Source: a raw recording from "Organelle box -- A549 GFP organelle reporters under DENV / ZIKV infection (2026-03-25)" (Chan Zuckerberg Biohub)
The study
Live A549 human lung adenocarcinoma cells, each well carrying one GFP-tagged organelle marker, were imaged in 3D on a spinning-disk confocal under Dengue virus, Zika virus or no infection (two uninfected wells). With this marker there are 6 Dengue fields, 8 Zika fields and 15 uninfected fields.

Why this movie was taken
It is one field of many in a survey of organelle markers under infection, not chosen for what it shows. It comes from Dengue well C3. Left: GFP-tagged ACTB, a marker for the actin cytoskeleton, as the archive's maximum projection, which may not span the cells' whole depth. Right: label-free phase reconstructed from brightfield, one plane. Scale 0.353 µm per pixel. There are 4 frames, at 0, 6, 12 and 18 h after the first; filming began an unspecified few hours after virus was added, and no dose is given. No channel reports which cells are infected. GFP is shown at gamma 0.7 with fixed contrast, and the brightest parts can saturate. Bleaching, drift and focus are uncorrected. Cells can move, divide or detach unseen between frames, and fields of one well may overlap.

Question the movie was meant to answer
Do GFP-actin distribution and brightness, cell shape and cell number change over 18 h in a Dengue-exposed well, and does any change differ from uninfected wells?

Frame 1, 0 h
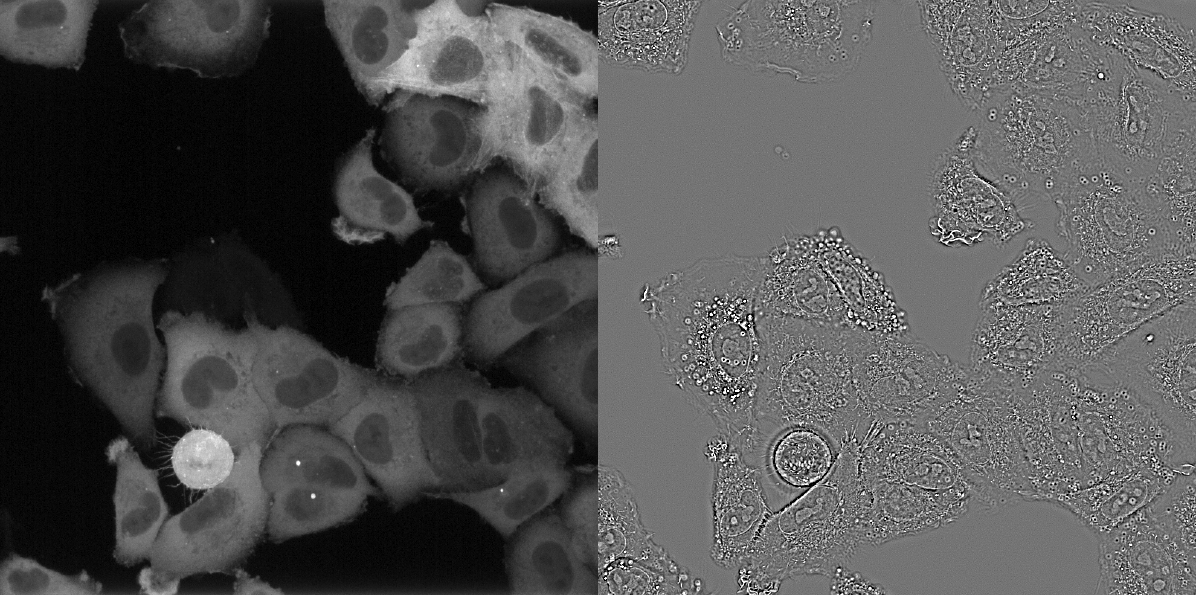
These A549 lung epithelial cells are attached in loose islands with cell-free gaps. They keep actin cycling between soluble monomers and filaments, which form the cortex, hold cell contacts and push out ruffles. GFP-ACTB reports both pools, so the even cytoplasmic signal probably includes much monomer. The nuclei look darker, as expected since exportin-6 returns actin to the cytoplasm (PMC6694222). Dengue replicates on ER membranes, and in other cells it has been linked to actin reorganisation (PMC2930870). The series asks whether actin, shape or cell number shifts here over 18 h.

At this first time point most cells are spread and in contact, without prominent stress fibres; only the bright upper cluster shows parallel actin bundles along its borders. Actin is concentrated in ruffles at some free edges, including the small cell in the gap. Marker level differs greatly between neighbours. Two adjoining cells are nearly dark, one of them already thick and granular with a beaded rim in phase, and a spread cell at the lower margin has almost no marker; uneven expression is the likeliest reason. One bright cell has rounded into a sphere tethered by retraction fibres, and a plate-like band inside it excludes GFP-ACTB, so it is most likely in metaphase rather than detaching. A neighbour appears binucleate and holds two compact GFP foci of unknown nature. Phase shows conspicuous vesicles or droplets in a few cells, but nothing here identifies infection.

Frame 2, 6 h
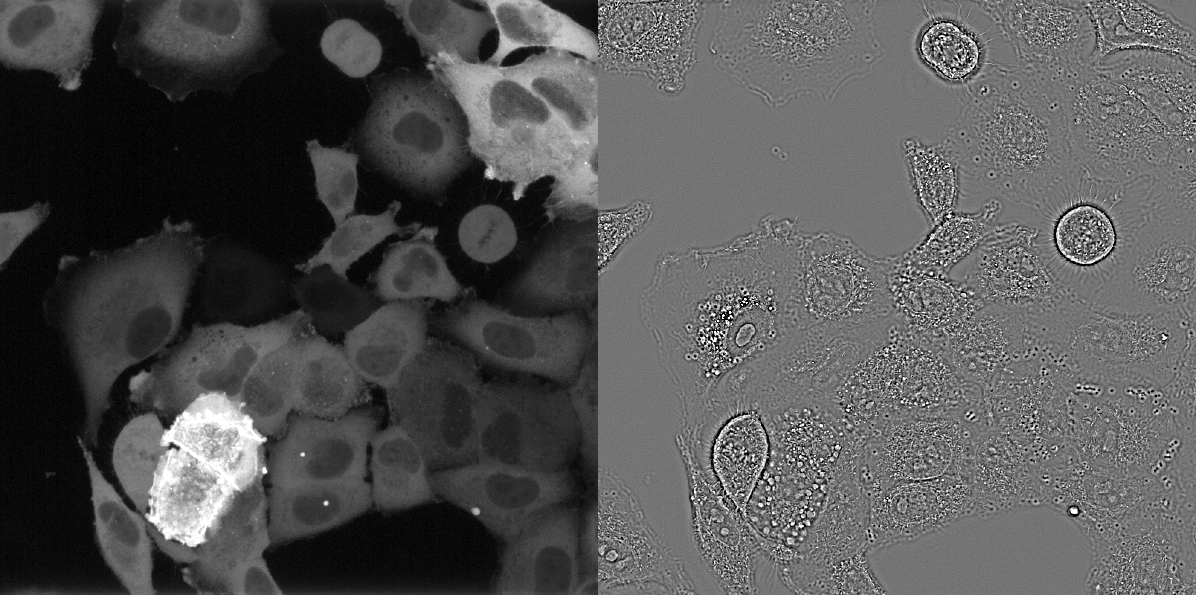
The culture is still cycling, with three cells in mitosis. In the upper field, one sphere holds a metaphase-like plate excluding GFP-ACTB, with retraction fibres visible in phase; a second rounded cell has a waist and a dark patch in each half, as in anaphase or early cytokinesis. A smooth, half-rounded cell in the lower island also has a plate-like row of dark spots, partly hidden by its bright neighbour. The earlier tethered sphere has been replaced, at the same spot, by two very bright cells sharing a straight border, most likely its daughters. Together they cover about four times its projected area, with actin concentrated at the shared contact and in knobbly, ruffling edges, as expected during respreading. Phase shows many vesicles or bead-like blebs there, so stress remains possible, and saturation hides how much actin has increased.

The small gap cell, whose nucleus looked two-lobed, now has a similarly labelled partner, probably from division. The two nearly dark cells have moved apart and spread, and other cells have moved in to join the islands. The "binucleate" cell looks instead like two neighbours, each with one focus. Nothing here shows a Dengue-specific effect; rounding for division is equally plain in uninfected fields.

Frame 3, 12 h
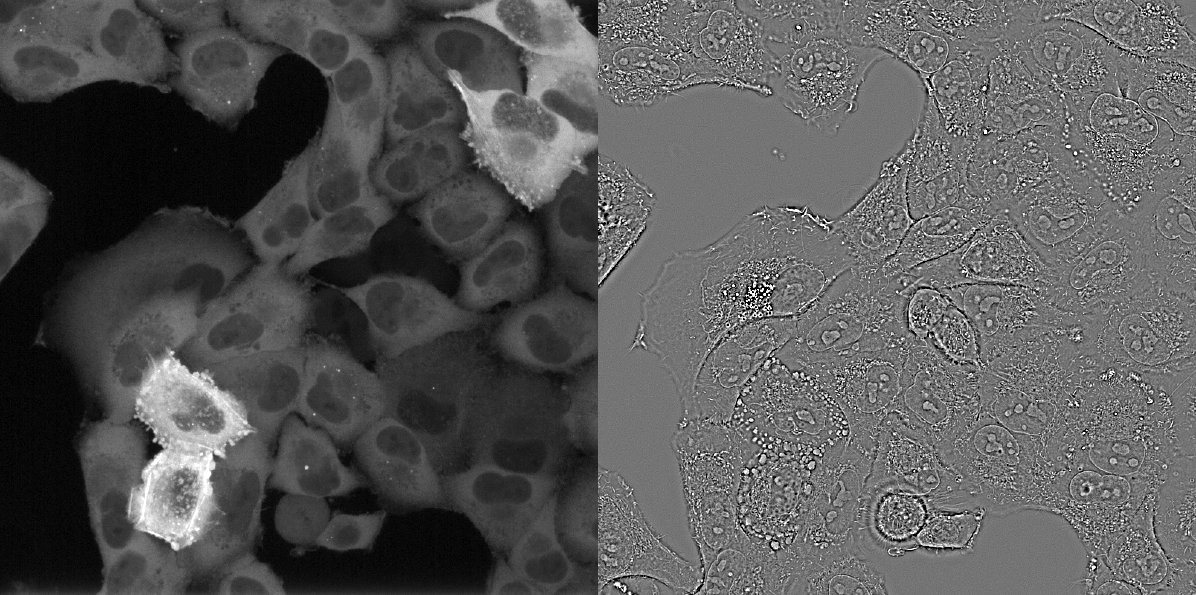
The culture is still growing and knitting together: both rounded cells of the upper field are gone, and spread cells, probably including their daughters, now join the upper and central islands. GFP-positive cover rises from about 60% to about 75% of the field, more than over the previous 6 h. Division and migration together explain this filling, although cells entering from outside the field may contribute. At the remaining gap, the broad edge cell keeps its ruffled margin.

The two brightest cells remain attached but have partly separated. Their surfaces still carry knobs and spikes, now with straight peripheral actin bundles, so respreading after mitosis no longer suffices as an explanation. A bright cell of the upper cluster, spread and with no sign of recent division, has developed a similar knobby edge behind a drawn-out tail. High marker expression, contractile tension or blebbing could all contribute; phase shows matching beads along both edges.

One nearly dark cell is still spread. The other has become a sharply outlined oval with a notch and two lobes, which could be a late division or two overlapping cells. Another cell has rounded beside the lower gap without a clear plate; mitosis and detachment are both possible. A few cells show fine GFP-ACTB puncta, of unknown nature. Nothing here shows widespread actin collapse or cell loss, but infection status remains unknown.

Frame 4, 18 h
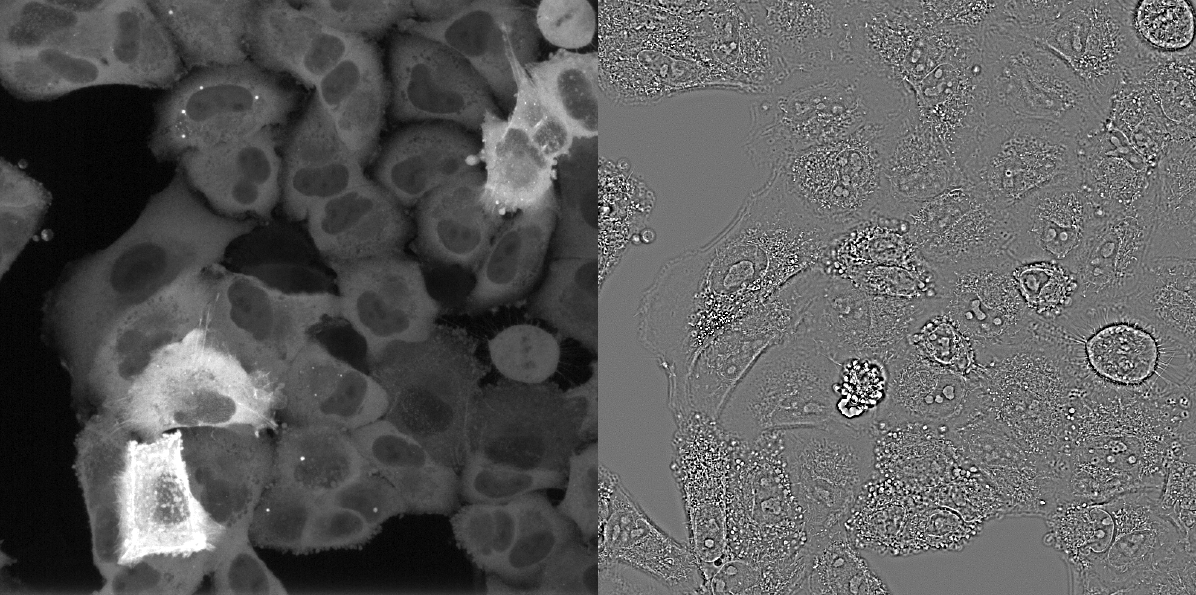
The culture keeps dividing, but some cells now look stressed. A large rounded cell with radiating retraction fibres in phase holds a row of dark, GFP-excluding patches like a chromosome plate, and a bright rounded cell in the upper corner has a clear metaphase-like plate, so both are probably mitotic. The lower-gap sphere has been replaced by spread cells, which favours division over detachment.

The two brightest cells have diverged: one has lost most of its knobs and spread into a fan with a broad lamella, fine actin bundles and an actin-lined concave rear, suggesting polarisation for migration. Its partner stays box-shaped, knobby and bounded by straight bundles, so the knobs are reversible in at least one cell and probably reflect local cortical tension. In the upper bright cluster, the knobby cell has become two compact cells with small nuclei meeting at a straight contact, still blebbing, so it has probably divided rather than simply contracted.

The nearly dark cells now number four: an adjoining pair and two separate compact ones, all granular or beaded in phase. Their increase from two makes division of the earlier oval more likely, and at least one such cell was already thick and beaded at 0 h. A strongly blebbed body beside the fan resembles an apoptotic cell. Similar blebbed bodies and knobby cells occur in uninfected wells of this survey, so crowding or ordinary turnover could explain them; with infection status unmarked, no virus effect can be assigned.

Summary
A549 cells keep actin cycling between monomers and filaments, using the filaments for the cortex, cell contacts and protrusions. At 0 h, loose islands showed ruffled free edges and very uneven GFP-ACTB levels. One bright tethered sphere held a metaphase-like plate. By 6 h three more cells were in mitosis, one of them waisted as in anaphase or cytokinesis, and the sphere had given way to two very bright cells at the same spot, probably its daughters. By 12 h spread cells had replaced the upper rounded ones and filled much of the upper gap, through division, migration and perhaps entry from outside the field. The bright pair had partly separated, with knobbly edges and straight actin bundles, an upper bright cell had grown a similar edge, and a nearly dark cell had become a two-lobed oval. By 18 h one bright cell had spread into a fan while its partner stayed box-shaped. The upper bright cell had probably divided into two compact, blebbing cells, four nearly dark cells were granular or beaded, and one body looked apoptotic. Two more cells were rounded with plate-like exclusions.

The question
Partly. Visible nuclei and mitotic cells rose from roughly 32 to 47 between 0 and 18 h, and GFP-positive cover from about 56% to 80% of the field (a threshold that misses the faintest cells), with no widespread loss. GFP-ACTB distribution changed strongly in only a few cells: the bright pair (6, 12 and 18 h) and the upper bright cell (12 and 18 h). Most other cells kept a diffuse cytoplasmic signal, darker nuclei and modest edge ruffles, and the median brightness of labelled areas stayed nearly flat. Division explains several shape changes. Two uninfected fields, one from each well, behave alike: cover rises from 43% to 74% and from 64% to 80%, median brightness is also nearly flat, and a knobby cell, paired foci and a blebbed body appear. Neither control field shows a cell as bright and boxy as the one here or a comparable group of compact dark cells, but these are few cells in few fields, infected cells are unmarked, and 6 h gaps break most identities. No change can be assigned to Dengue.

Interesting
1. Nearly dark cells look compact, granular or beaded (12 and 18 h). They number two at 0 h, one already thick and beaded, and four at 18 h, so they are probably a dividing group of low expressers. A cell with almost no marker stays spread throughout, so low marker alone does not predict the change. Stress or infection remains possible. Tracking every few minutes, then staining for viral NS3 or E protein and cleaved caspase-3, would test it.

2. The probable sister cells together cover about four times the sphere's projected area and are at least a fifth brighter per area at 6 h (saturation makes this a minimum), then take different shapes by 18 h. Raised GFP-ACTB or filament build-up could drive high cortical tension, with one sister later escaping by polarising. The divergence is clear; its cause and their kinship are not certain. Unsaturated imaging, phalloidin, phospho-myosin staining and ROCK inhibition would help.

3. Compact GFP foci mark two neighbouring cells at 0 and 6 h, and a few cells still have foci at 18 h. Similar foci occur in an uninfected field, so they need no infection. They could be actin aggregates, actin on vesicles or autofluorescent lysosomes. Their presence is clear, but continuity and identity are uncertain. Phalloidin, LAMP1 staining, photobleaching and unlabelled controls would distinguish these.

